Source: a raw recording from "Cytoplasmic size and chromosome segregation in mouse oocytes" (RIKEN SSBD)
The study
The authors artificially decrease or enlarge the cytoplasm of mouse oocytes, film controls alongside, and ask whether cytoplasmic size affects the acentrosomal spindle and chromosome segregation in meiosis I.

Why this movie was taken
It is one of many recordings made to compare oocytes of different cytoplasmic size. Whether this oocyte was halved, doubled or a control was not recorded, nor was its stage at the first frame. Left panel: confocal fluorescence, a maximum projection of 11 planes 4 µm apart; green (EGFP channel) is probably spindle microtubules and magenta (mCherry channel) probably chromosomes, both inferred because the archive names no markers. Right panel: transmitted light, middle plane only. Each panel is 53 µm wide (0.119 µm per pixel), so it may not hold the whole cell. There are 172 frames about 4.86 min apart, from 0 to 831.8 min, but 93 are missing and black, so events may be lost. Jumps of the whole field are probably microscope re-centring. Images are smoothed, gamma 0.8, with fixed contrast per channel; bleaching is uncorrected. The recording was not chosen for what it shows.

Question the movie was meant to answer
How do the green and magenta signals change in shape, arrangement and position over the recording, and does the oocyte divide, and if so when?

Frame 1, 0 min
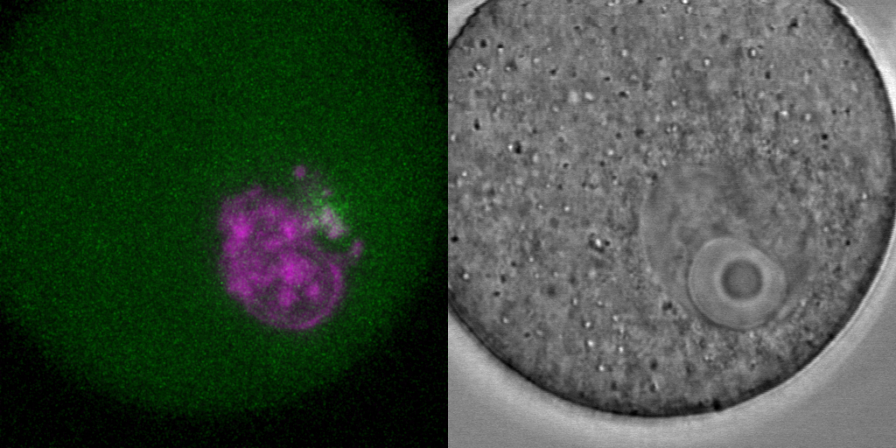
This is a mouse oocyte in meiosis I, still in or just leaving prophase arrest. Its large nucleus, the germinal vesicle, holds paired homologous chromosomes. Normally, Cdk1 activation breaks the nuclear envelope down. With no centrioles, the oocyte then builds its spindle from microtubules nucleated around the chromosomes and by acentriolar microtubule-organizing centres (MTOCs), which are sorted into two poles. Over hours the bivalents align, the spindle moves to the cortex, and homologues separate as a small polar body is extruded. The experiment asks whether cytoplasmic volume, which sets the supply of spindle components and dilutes nuclear factors, alters spindle assembly and segregation.

Here the nucleus lies off-centre, with a prominent vacuolated nucleolus still visible in transmitted light. Chromatin is not yet condensed into separate bivalents: the probable chromosome marker fills the nucleus, with brighter patches likely to be heterochromatin and a rim around the nucleolus. The probable microtubule marker is mostly diffuse in the cytoplasm, as expected if most tubulin is unpolymerized, but concentrates beside an irregular nuclear edge, probably at an MTOC. That indentation could mean breakdown is near. The small specks outside the nucleus are unidentified. The cell looks roughly 55 µm across, smaller than a typical full-size oocyte, so it may have been halved, but this is a guess.

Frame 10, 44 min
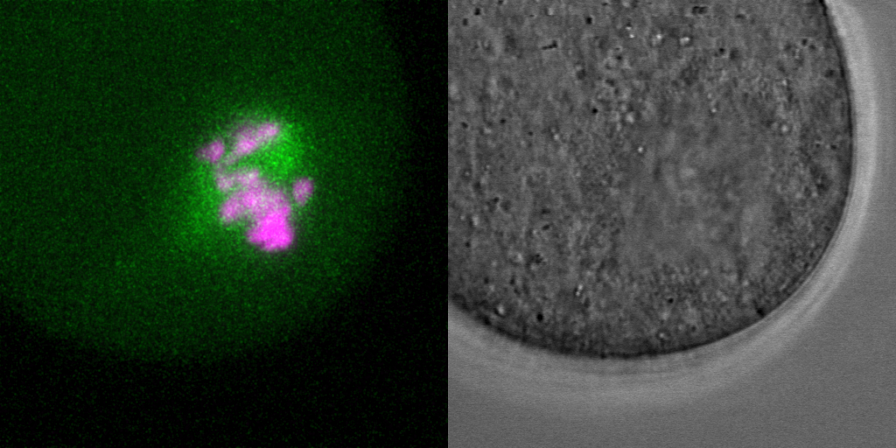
The oocyte has left prophase arrest: within these 44 minutes the germinal vesicle broke down and meiosis I began. Transmitted light no longer shows a nuclear boundary or nucleolus, only a smoother, granule-poor region where cytoplasmic organelles have not yet fully mixed in. The chromatin has condensed from a nucleus-filling haze into compact rods and clumps, probably bivalents. The brightest clump may be several overlapping bivalents, perhaps ones that had been gathered around the nucleolus.

Microtubules now concentrate around and between the chromosomes, most densely in a patch between the upper group and the main mass. This fits rising Cdk1 activity opening the nucleus to tubulin, with chromatin-generated Ran-GTP and MTOCs promoting polymerization there, though neither is shown directly. The array has no two clear poles and the chromosomes are not aligned, so this is early prometaphase, before a bipolar spindle. The exact time of breakdown is not shown.

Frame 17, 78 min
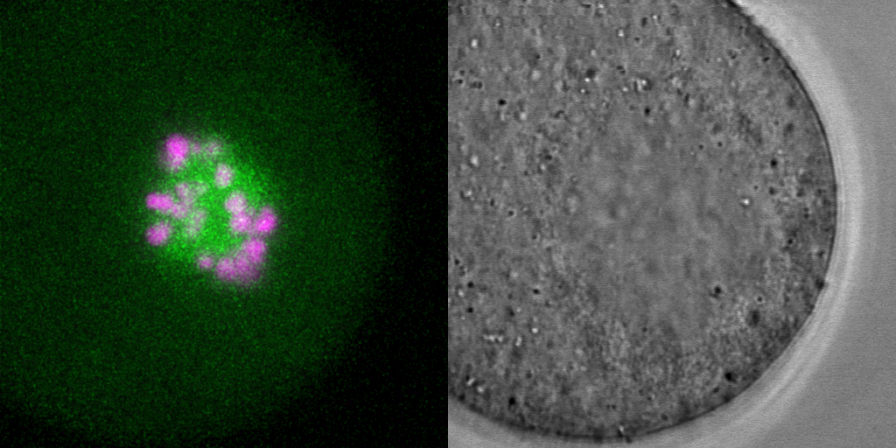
The oocyte is turning its early prometaphase cluster into a microtubule ball with chromosomes spread over it. Until about 58 min the bivalents stayed in an upper group and a lower main mass, with microtubules densest between them. By 68 min the main mass had loosened, and by 78 min compact, mostly separate bodies surround a broader microtubule mass. Those overlying its interior may sit on its upper or lower surface, since the projection removes depth.

In other mouse oocytes, chromosomes are carried outward along microtubules to the ball's surface before forming a belt around its middle. Motors on chromosome arms and growth of the ball probably both contribute here. Spreading the bivalents would expose their kinetochores to microtubules, but attachments are not visible.

There are still no distinct poles and no metaphase plate. The complex seems to lie a few micrometres nearer the cell centre, judged against the cortex, and the surrounding cytoplasm remains granule-poor.

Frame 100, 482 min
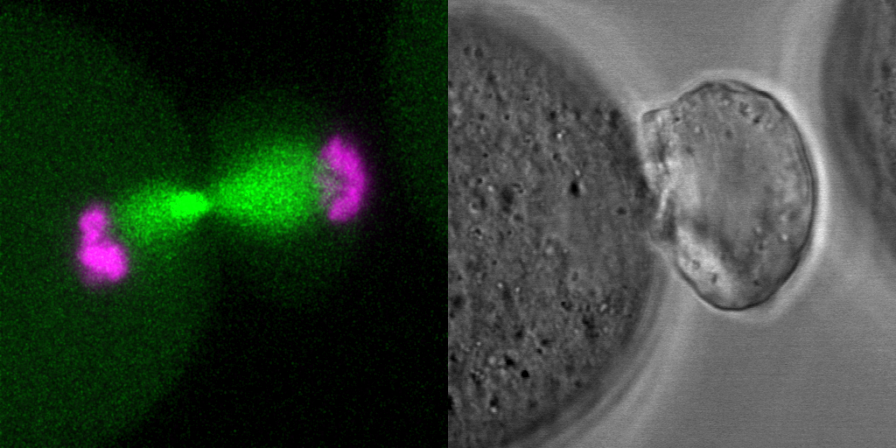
The oocyte is completing meiosis I: it has separated its homologues into two sets about 30 µm apart and extruded a first polar body, so this is telophase I. Nearly the whole interval was lost, so bipolarization, alignment, migration to the cortex and anaphase onset were not seen. The surviving spindle suggests that anaphase was recent. About 7.5 h after nuclear breakdown is near the usual time for mouse oocytes.

A tight waist divides the spindle microtubules between the two cells, consistent with an actomyosin ring having squeezed antiparallel bundles into a forming midbody. The densest microtubules lie just on the oocyte side of the waist, while a broad array fills the polar body up to its curved chromosome plate. The oocyte's set is an uneven clump. No chromosome lags between the sets, but they cannot be counted, so correct segregation is unproven. Whether the cytoplasmic bridge has been severed is also unclear.

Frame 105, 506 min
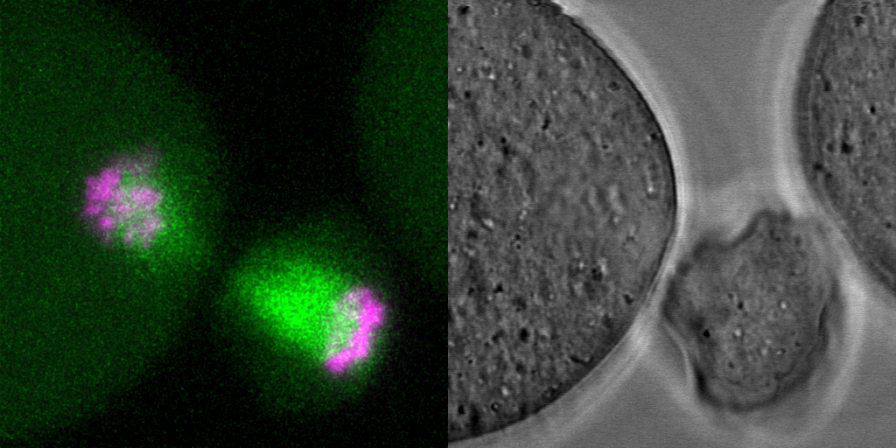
The oocyte is dismantling the link between its two cells and probably starting to turn its retained chromosomes toward meiosis II. The dense midbody microtubules shrink steadily, leaving a thin, faint strand by 501 min and no visible connection at 506 min. This fits depolymerization of the central spindle before abscission, but the membrane bridge itself is not resolved. The polar body also swings around the oocyte surface and its outline becomes ruffled, as if less firmly tethered.

The oocyte's compact chromosome set loosens into many small bodies, probably dyads, with microtubules now overlapping them. Mouse oocytes normally pass into meiosis II without re-forming a nucleus, as Cdk1 activity rises again, and no nucleus appears here. Some of the apparent spreading may be the set tilting to face the viewer.

The polar body instead keeps a dense microtubule array and a curved chromosome plate, so the two cells are dismantling the shared spindle unequally.

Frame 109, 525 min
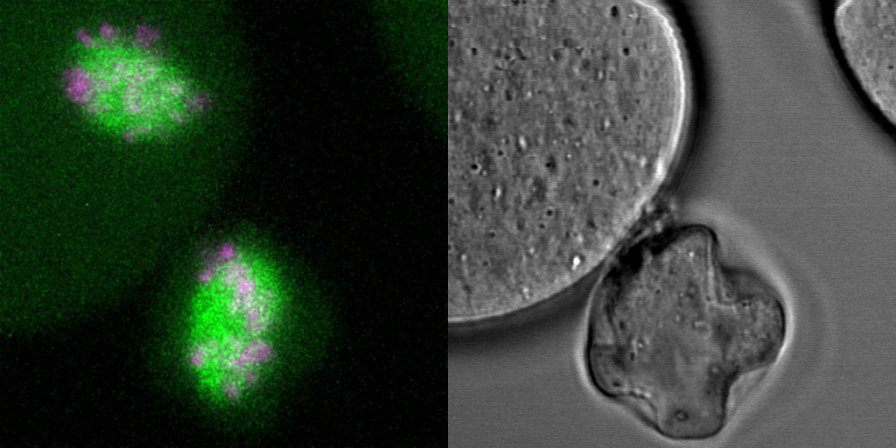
Both cells are now rebuilding microtubules around their chromosomes, so the oocyte has probably entered prometaphase II, and its polar body is following. In the oocyte, the tubulin signal brightens steadily beneath the dyads, which spread from a cluster over a broad oval array about 15 µm long. This resembles the microtubule ball of early meiosis I, with no clear poles or plate yet.

The polar body keeps a curved chromosome plate, about 9–10 µm wide, until 511 min. The plate then seems to turn face-on: by 516 min it looks round but no wider, so little of that change need be scattering. True dispersal follows, because the chromosomes stretch over about 13 µm at 520 min and 15 µm at 525 min, wider than the plate ever was, while the old midzone array facing the oocyte fades and a new array lengthens to about 17 µm. The earlier contrast in dismantling therefore looks more like a short delay in the polar body. Rebounding Cdk1 activity in both cytoplasms, with chromatin-driven nucleation, could explain this near-synchrony.

The polar body's surface also folds into deep lobes, perhaps through cortical contraction or volume loss. No nucleus re-forms, and abscission remains unresolved.

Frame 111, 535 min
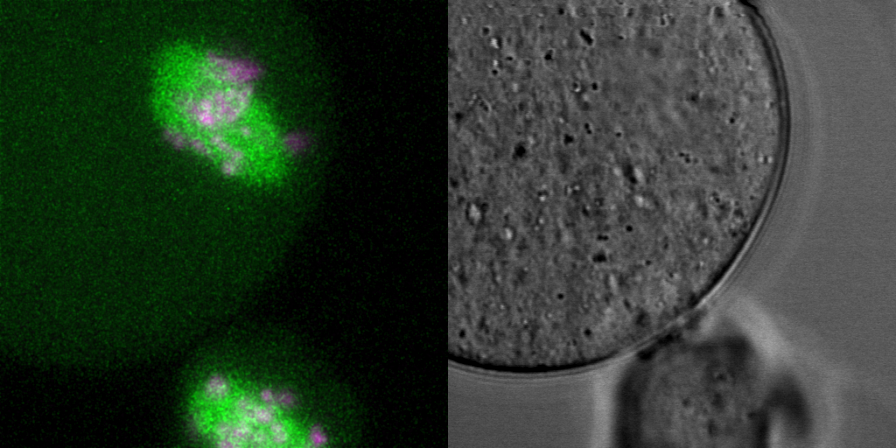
The oocyte's meiosis II microtubule ball is probably becoming bipolar. Its oval array lengthens from about 15 to nearly 20 µm without widening much, and by 535 min both ends are largely free of chromosomes. At 525 min dyads fringed the array from end to end, whereas most now lie over its middle, though a clump and a single outlier still project on the cortical side. Kinesin-5 sliding antiparallel microtubules apart, with acentriolar MTOCs sorted outward, could drive this, while kinetochore and chromosome-arm motors draw dyads inward. None of these is labelled, and a tilt or focal shift could account for part of the lengthening.

There is no tight metaphase plate, so this is still prometaphase II. One end lies closer to the cortex, leaving the array oblique to the surface.

The polar body keeps a dense, elongated array, with chromosomes strung along its length at 530 min and no plate. It then turns and partly leaves the field, so its progress cannot be compared. Neither cell re-forms a nucleus.

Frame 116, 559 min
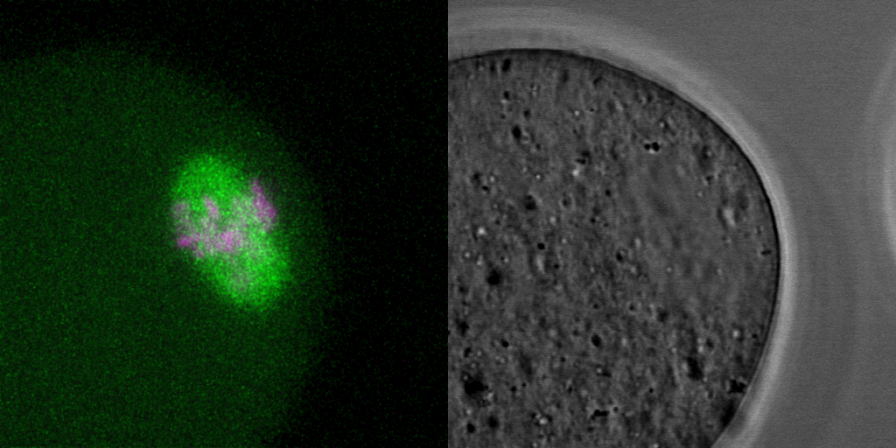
The oocyte is congressing its dyads onto a bipolar meiosis II spindle, but has not finished. The outlier on the cortical side at 535 min is still separate at 540 min and no longer distinct at 545 min, so it probably joined the others. By 550 min most dyads form a broad, ragged belt across the middle, leaving microtubule-rich, blunt ends, as expected when poles are organized by several MTOCs rather than centrosomes. This strengthens the earlier reading of bipolarization; length stays near 20 µm, suggesting that sliding and microtubule turnover now roughly balance.

From 550 min some rods still lie off the belt, toward the poles, and at 559 min the belt remains uneven. Dyads may be correcting attachments, with chromosome-arm and kinetochore motors moving them inward, but neither is labelled. This is late prometaphase II, without anaphase.

The spindle also settles against the cortex. Its centre moves from about 12.5 to 10 µm from the cell edge, and by 559 min it turns from oblique to nearly parallel with the surface. It keeps the same place around the cell while turning, so the spindle probably pivoted within the oocyte, although rolling out of the focal plane could contribute. In other mouse eggs, actin actively holds the metaphase II spindle close and parallel to the cortex (PMC8448345). The polar body still holds microtubules and chromosomes until it leaves view after 545 min.

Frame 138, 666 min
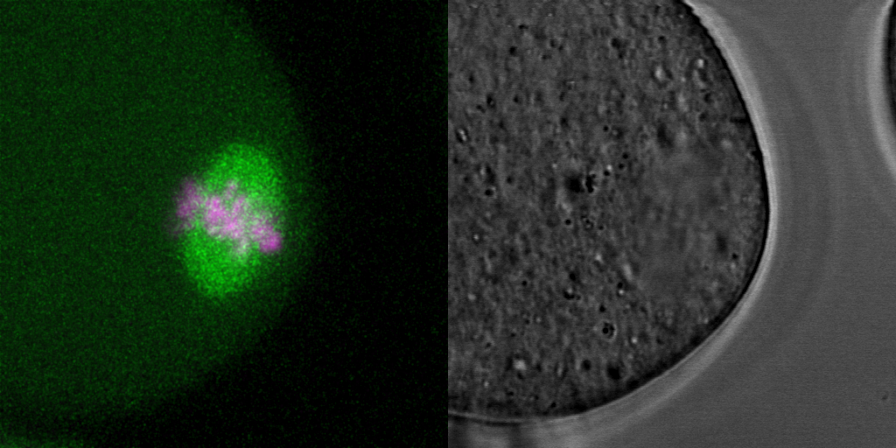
The oocyte has brought its dyads to the spindle equator and has probably reached metaphase II. Alignment is slow and not one-way: at 579 and 593 min dyads still cover much of the spindle, with separate rods off the belt. The belt is narrow at 603 min, broad again at 613 min, and then stays about 6–7 µm thick from 632 to 662 min, narrowest at 662 min, leaving microtubule-filled, blunt poles free of chromosomes. In another study, congression in meiosis II took 70 ± 20 min (PMC6680117), so roughly two hours from the separation of the dyads at 506 min is long. Repeated detachment and reattachment of kinetochores could explain the delay, but attachments are not visible and tilt also changes the apparent belt.

At 666 min the plate is only slightly broader. The dyads stay in one group, so there is no anaphase. Unfertilized mouse oocytes normally hold here because Emi2 inhibits the APC/C, though a true arrest needs longer observation.

The spindle stays about 16–19 µm long, nearly parallel to the cortex. The cortex beside it is already more sharply curved at 559 min than the rest of the cell and remains so, with a local radius near 20 µm by 574 min against about 27 µm overall. In other mouse eggs, Ran-GTP from chromatin organizes a cortical actin cap that holds the spindle there (PMC8448345), which could account for the bulge.

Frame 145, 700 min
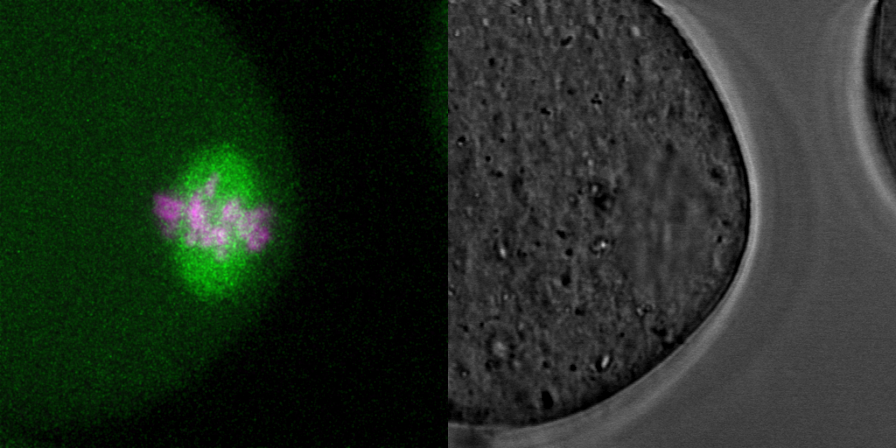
The oocyte is holding its dyads on a bipolar meiosis II spindle without separating them, and much of the apparent loosening is probably tilt. The spindle stays about 16–18 µm long with blunt, mostly chromosome-free poles, which suggests that microtubule growth and loss, sliding and turnover are balanced. The belt's thickness alternates between about 7 and 8 µm within single 5-min steps. It looks broad when the spindle looks short, as at 681 min, and narrow when the spindle looks long, as at 686 min, which is what a stable plate seen from changing angles would do. Single rods still reach poleward at 696 and 700 min, so some dyads may be less tightly aligned. In other mouse eggs, dyads keep stable positions at metaphase II (PMC6680117), which also argues against large oscillations. The reading of metaphase II therefore stands.

The spindle and belt rock together by roughly 35° between 681 and 700 min while keeping the same place around the cell, so the spindle probably pivots beside the cortex, or rolls with the cell, rather than losing its alignment. Some dyads project beyond the spindle's flanks, where microtubules are sparse. With no anaphase, the state fits Emi2-dependent restraint of APC/C, but incomplete alignment could also delay division.

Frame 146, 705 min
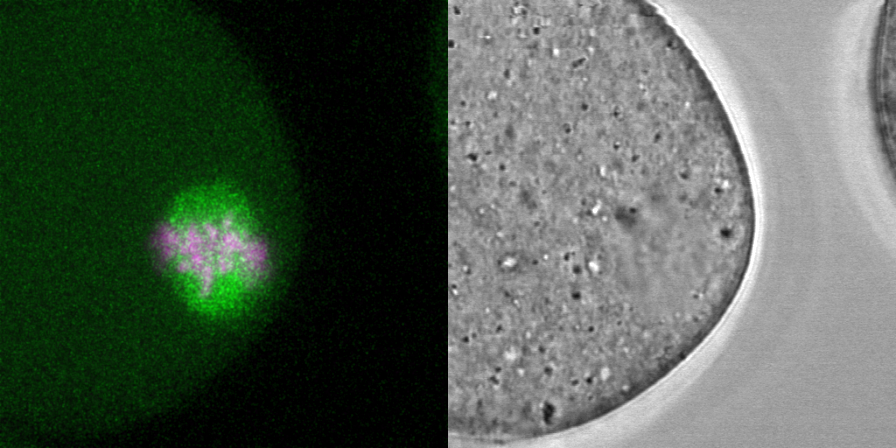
The oocyte still holds its dyads together on a bipolar meiosis II spindle, with no anaphase, but the whole spindle has shifted along the cortex. Relative to the cell's centre, microtubules and chromosomes move together by about 2 µm, parallel to the nearby cortex and at unchanged depth, about 10 µm from the edge, and the granule-poor zone moves with them. Cortical actin flow, or rolling that carries the spindle and cortex together, could drive it. The granules cannot decide between these, because their pattern in this single plane changes between almost every pair of frames.

The dyads now cover the spindle's middle more evenly, filling gaps seen at 700 min, while one rod points toward a pole. The spindle also looks shorter, about 16 rather than 17.5 µm. A plate tilting toward the viewer would explain both changes without new congression or spindle shrinkage. Neither metaphase II arrest nor persistent attachment correction can be settled from this step.

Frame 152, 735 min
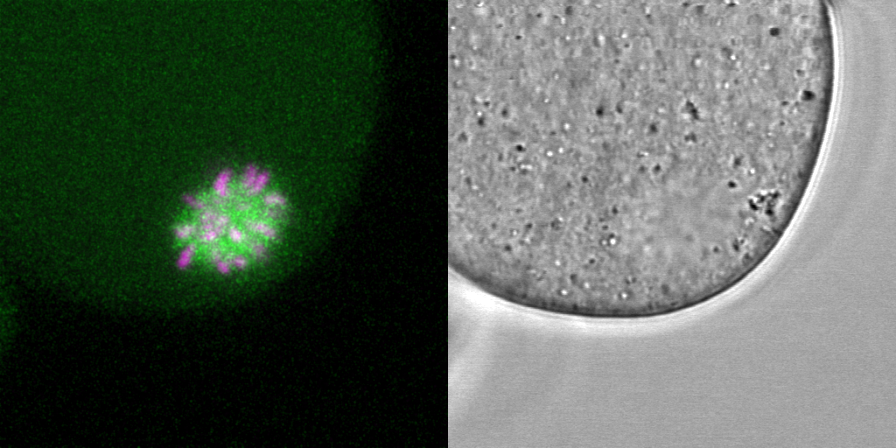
The oocyte's meiosis II spindle travels along the cortex and probably rotates to point along the viewing axis, so its dyads now appear as a plate seen face-on. Between 705 and 735 min the spindle swings about 40° around the cell, some 14 µm of arc, while staying 18–19 µm from the cell centre; the most sharply curved stretch of cortex keeps pace beside it. Rolling of the whole cell would carry spindle and cortex together, but a spindle gliding with its own actin cap would look the same.

From 705 to 720 min the spindle tilts and its microtubule-rich poles become progressively covered by chromosomes. By 725 min neither pole projects separately, and dyads fill a round area about 13 µm across, matching the 13 µm belt seen side-on at 705 min. That match favours turning over collapse into a ball, although the projection cannot exclude collapse. Rods at the rim point outward, probably chromosome arms extending beyond the sparse outer microtubules, while others are spaced through the interior. In other mouse eggs, the microtubule network pushes metaphase II chromosomes apart across the plate (PMC11423871), which fits this spacing.

The dyads stay in one group through 735 min, giving no sign of anaphase II.

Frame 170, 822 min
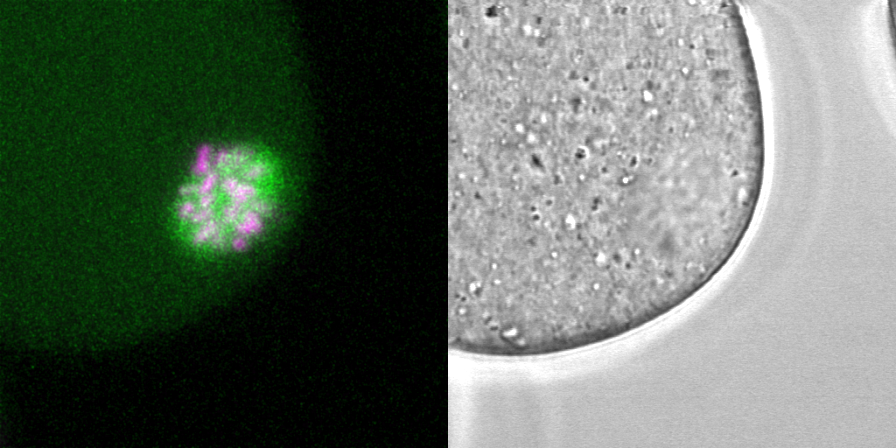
The oocyte has kept its meiosis II spindle bipolar while turning it, which favours rotation over the collapse I could not exclude at 735 min. A microtubule-rich pole begins to emerge from behind the dyads at 749 min, and by 754 min both poles show. After partly hiding again, by 778 min the spindle lies side-on, about 18 µm long, with blunt, chromosome-free poles and a belt about 13 µm wide. It stays roughly side-on through 807 min, then tilts again by 822 min, when dyads cover a rounded area.

The spindle also travels back the way it came: from about 740 to 800 min it swings some 35° around the cell, still 18–19 µm from the centre, and the sharply curved cortex stays beside it. Rolling of the cell back and forth is a likely cause, though cortical actin flow could contribute. The bulge keeping its place over the spindle suggests that the two are linked.

The belt is ragged even at 778 min, so some looseness may be real, perhaps from chromosome movement or incomplete attachment. The dyads nevertheless stay in one group, with no furrow or second polar body. More than two and a half hours after the plate tightened at 632–662 min, this makes a metaphase II hold more likely, consistent with Emi2 restraining APC/C, though an attachment-dependent delay remains possible.

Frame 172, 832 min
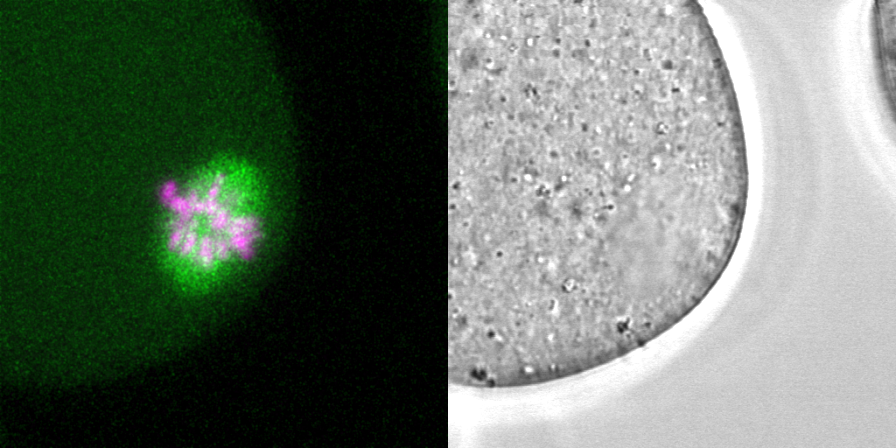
The oocyte ends the recording still holding its dyads together on a bipolar meiosis II spindle. Both microtubule-rich poles re-emerge from behind the chromosomes by 827 min, and by 832 min the spindle is again about 17 µm long. Recovering that length within 10 minutes, while the spindle keeps its place and depth beside the cortex, fits continued tilting of the spindle, or rolling of the cell, better than collapse and rebuilding.

In this oblique view, many dyads encircle a small microtubule-filled gap, suggesting a ring-like plate around central fibres. One rod still points toward the cortical-side pole, and others project past both flanks, so alignment is not tight, though projection exaggerates the spread.

With no anaphase II or second polar body, the oocyte shows one completed segregation, already in telophase I by 482 min, then a probable metaphase II hold. Emi2 could maintain it. Imperfect attachments remain an alternative, but in other mouse eggs more than 20% of attachments are still merotelic or lateral at metaphase II (PMC6680117), so a few loose dyads would not be unusual. The effect of cytoplasmic size cannot be judged from this cell alone.

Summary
A mouse oocyte divides without centrosomes. Chromatin and acentriolar MTOCs promote microtubule assembly, motors shape a bipolar spindle, and an off-centre spindle lets the oocyte discard half its homologues in a small cell. At 0 min this oocyte still had a germinal vesicle with a nucleolus. By 44 min the nucleus had broken down and the chromatin had condensed into probable bivalents among microtubules, and by 78 min these surrounded a microtubule ball. Bipolarization, alignment and anaphase I fell in missing frames. At 482 min the oocyte was in telophase I, with two chromosome sets about 30 µm apart and a polar body.

The midbody microtubules faded by 506 min. Without re-forming a visible nucleus, the oocyte built a second array, which became bipolar between about 535 and 559 min, settled about 10 µm from the cortex and nearly parallel to it, and held its dyads in a narrow belt at 632–662 min. The spindle then changed orientation repeatedly. Between about 700 and 800 min it swung some 50° along the cortex and most of the way back, perhaps through cell rolling, but it stayed bipolar with no anaphase II through 832 min. This is probably a metaphase II hold, which Emi2 would explain, although incomplete attachment could also delay division.

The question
The movie answers this partly. The oocyte did divide once: 482 min shows chromosomes on both sides of a constricted spindle, with the polar body outside the oocyte. Division began somewhere after 78 min, and probably not long before 482 min, but the gap hides its onset, and final abscission was not resolved.

The probable chromosome signal went from nucleus-filling (0 min) to condensed bodies (44 min), two separated sets (482 min), then one group on a second spindle (559–832 min). The probable microtubule signal went from diffuse to a ball (78 min), a telophase spindle, and a bipolar spindle near the cortex. No second division appeared. Segregation accuracy and the effect of cytoplasmic size cannot be judged.

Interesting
First, the polar body looked large, about 20 by 27 µm at 482 min, and rebuilt microtubules around dispersed chromosomes by 525 min. It may have inherited enough cytoplasm and Cdk1 activity to attempt its own meiosis II spindle. Another oocyte of the same set, with a polar body roughly 20 µm across, did likewise, so this is not unique to this cell. I am fairly confident of the rebuilding, but not of its cause. Whole-cell volumes and a Cdk1 sensor, compared across oocyte sizes, would test this.

Second, dyads projected beyond the spindle's flanks and rods lay off the belt as late as 832 min. Alignment may be imperfect, perhaps because the spindle is small for its chromosomes. My confidence is low, because the belt looks broad mainly when the spindle looks short, as tilt would produce. Finer optical sections with kinetochore labels and cold-stable microtubule assays would help, as would activation to see whether the dyads separate correctly.

Third, the cortex beside the meiosis II spindle was more sharply curved than the rest of the cell from about 560 min, and this bulge followed the spindle along the cell edge and back. Chromatin-derived Ran-GTP may be remodelling cortical actin, as in other mouse eggs (PMC8448345). My confidence is moderate that the bulge belongs to the spindle and low on its cause. Live F-actin imaging with Ran or Arp2/3 inhibition would test it.

